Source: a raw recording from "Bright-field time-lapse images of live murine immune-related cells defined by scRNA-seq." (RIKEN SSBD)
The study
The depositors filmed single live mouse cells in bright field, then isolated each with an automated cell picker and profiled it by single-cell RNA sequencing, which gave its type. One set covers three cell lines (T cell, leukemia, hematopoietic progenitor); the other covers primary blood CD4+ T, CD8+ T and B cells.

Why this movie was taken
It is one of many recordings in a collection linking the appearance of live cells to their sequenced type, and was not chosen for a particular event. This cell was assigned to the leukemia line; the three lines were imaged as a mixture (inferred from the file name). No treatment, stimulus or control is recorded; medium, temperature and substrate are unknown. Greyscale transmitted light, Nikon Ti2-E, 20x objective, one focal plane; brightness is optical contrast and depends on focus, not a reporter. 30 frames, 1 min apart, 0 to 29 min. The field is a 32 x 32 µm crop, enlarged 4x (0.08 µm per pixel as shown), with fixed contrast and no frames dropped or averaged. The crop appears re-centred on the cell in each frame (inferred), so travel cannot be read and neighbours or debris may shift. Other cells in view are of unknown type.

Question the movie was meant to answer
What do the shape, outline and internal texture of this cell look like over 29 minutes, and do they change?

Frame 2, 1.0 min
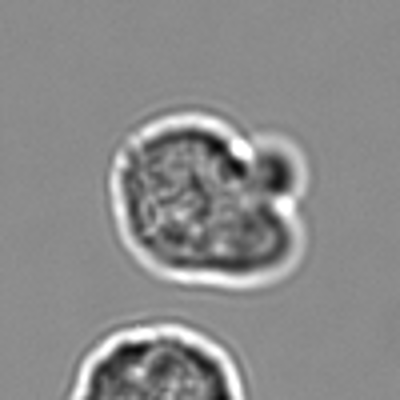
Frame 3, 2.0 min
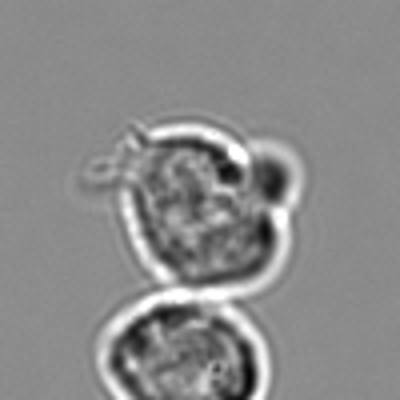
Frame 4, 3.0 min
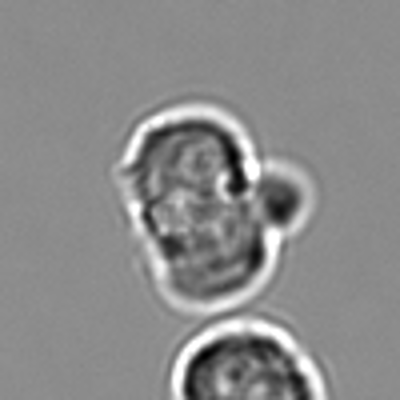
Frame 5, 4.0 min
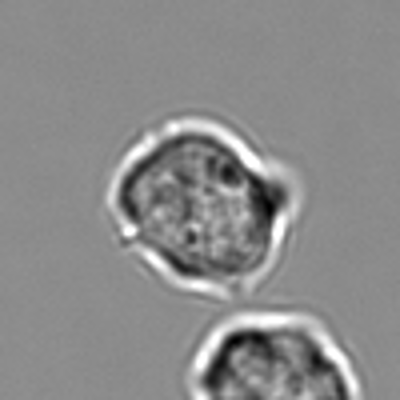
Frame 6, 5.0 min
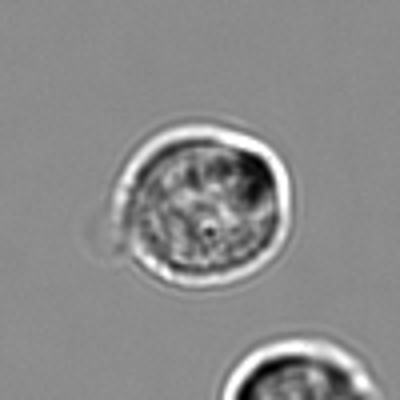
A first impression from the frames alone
Knob keeps its size while the body squeezes: a mechanically separate compartment?. Seen: whenever the knob is in profile it is a smooth dome about 4-5 µm wide, both when the body is round (12, 22 min) and when it is strongly elongated or angular (3, 8, 15, 19, 24 min). Its height and neck change, but it does not visibly swell during squeezes that push granular cytoplasm into lobes elsewhere. Known: a weak-cortex bleb in other cells expands and retracts over seconds to a few minutes and should respond to pressure. Inference: the knob may have its own stiff cortex or packed contents, a neck that limits flow, or be a partly sealed fragment or an attached small body, not a pressure-driven bleb. Continuity of its contents with the body looks likely at 12 and 25-29 min, but one focal plane cannot prove it.

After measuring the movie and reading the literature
Leukemia cell's persistent knob resembles a rear uropod
A leukemia cell carries a small dome in 28 of 30 one-minute frames whose width does not follow the changing shape of the rest of the cell; because two of three other leukemia cells also carry one, usually away from their active edge, it is most simply the known rear tail of a crawling white blood cell, though no marker or movement track proves it.

Tests that cannot be run come first: no marker, no migration track, no 3D volume and no photobleaching exist here, so what the knob is and how it behaves mechanically are inferred.

Seen: the dome is in profile in 28 of 30 frames. At 5 and 6 min the outline is smooth, with a dark patch under the same edge; the cell may have rolled, or the knob flattened. In the 21 of 28 frames with consistent fits it measured 5.1 ± 0.8 µm, unrelated to body elongation (rho 0.04) or irregularity (rho -0.14). The method recovers imposed 10% changes of scale. Yet 16% scatter in width is about 50% in volume. "No visible link to squeezing" holds; "keeps its volume" is not shown.

Could the data handling create it? Re-centring the crop, 4x enlargement and fixed contrast do not make a knob, and nothing was averaged. Projection and focus do matter: the knob's halo is dimmer than the body's in 28 of 28 frames, so part of the width scatter, and its loss at 5-6 min, may be optical.

Comparison: 2 of 3 other leukemia cells carry a knob in 30 of 30 frames, 6.3 µm in one and 3.7 µm on a stalk in the other, again unrelated to body shape. The third is round and has none, nor has the one progenitor cell. One T-cell bleb vanished within a minute.

In the three knobbed cells the largest protrusion lies more than 120 degrees from the knob in 11 of 13, 9 of 12 and 20 of 27 scored frames. A test respecting serial correlation supports this opposition in the two cells whose knob turned, but not in the main movie, where the knob hardly moved and 19% of shifts did as well. The second front-edge proxy failed in one of three cells. Granules gathering near the knob passed in only one of three.

A persistent pole opposite the protruding edge is what a uropod is. Leukemic T cells keep stable uropods and, when microtubules are lost, bleb and form only transient ones; Rho kinase, myosin and ezrin-family proteins shape the rear. I put a uropod at 65%, an attached body or remnant at 20%, an ordinary bleb at 8% and a truly separate compartment at 7%. The reader was right that a simple short-lived bleb fits poorly; a sealed compartment is not needed. The record reports nothing about knobs, and no paper was found. The claim covers these cells only, not the line.

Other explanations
Attached small body, apoptotic fragment or retained division remnant (about 20%). For: rounded, different focal plane, a bright boundary across the neck in some frames, a nearly complete sphere in plate3_21. Against: an apparently open neck at 12 and 25-29 min, a tapered stalk in plate11_21, opposition to protrusions. A passively carried body could also end up at the rear, so opposition does not exclude it.
Mechanically sealed or unusually stiff compartment (about 7%). For: width uncorrelated with body shape in 3 of 3 knobbed cells. Against: a null correlation is not a test of stiffness; pressure, stiffness and exchange were not measured; projected shape is not pressure; a uropod or an attached body predicts the same.
Ordinary pressure-driven bleb (about 8%). Against: persistence at one site across 29 min, v one T-cell bleb gone within 1 min. For: frames 6-7 could be retraction and regrowth, one of the reader's own refuting outcomes if at a new site; it returned on the same side. Rolling over the body is equally possible.
Optical artefact: see the full report. The knob is not one; part of its width scatter is.

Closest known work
Nearest: PMC2808253 (opened, passages read). CCRF-CEM leukemic T cells on ICAM-1 form a stable rear uropod and a front lamellipodium; with nocodazole they bleb and form small uropod-like protrusions that appear transiently and retract. Same: stable rear structure contrasted with transient blebs in a leukemia line. Differs: human, chemokine, ICAM-1, no width-versus-body-shape measure in the passages read. Left as new: only the knob widths and their lack of correlation with body shape in 3 mouse cells.
PMC9763939 (opened, passages): leukemic B-cell lines in confinement with pronounced uropods and vesicles gathered in them.
PMC7010256 (opened, passages): CLL cells polarise spontaneously (10-38%), CD50 in the uropod.
PMC3619129 (opened, passages) and review PMC7073024 (opened, passages): ERM proteins, flotillins, Rho kinase and myosin shape the uropod; ERMs reinforce rear membrane tension. A known basis for a distinct rear cortex, not measured here.
PMC2794375 (not opened, abstract only): flotillins accumulate in the uropod of lymphoid, myeloid and primitive hematopoietic cells.

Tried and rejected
Gradient-based circle fit: locked onto interior texture. First width-versus-shape correlation (rho 0.55 with AR, -0.88 with solidity): circular, replaced by a fixed-size removal. Neck width and protrusion height: not usable, the halo fills the notch (that run's height v solidity rho of -0.48, p 0.01, is not trusted for the same reason, but it points against independence). T-cell bleb size varied with starting point (6.9-8.1 µm); only its disappearance is used. Dimmest-halo direction failed in plate11_21. Granules near the knob, first noted by eye, held in only 1 of 3 cells under the time-shift test. Uniform-null p values from a check ignore serial correlation and are not relied on. Knob centres were placed by eye.

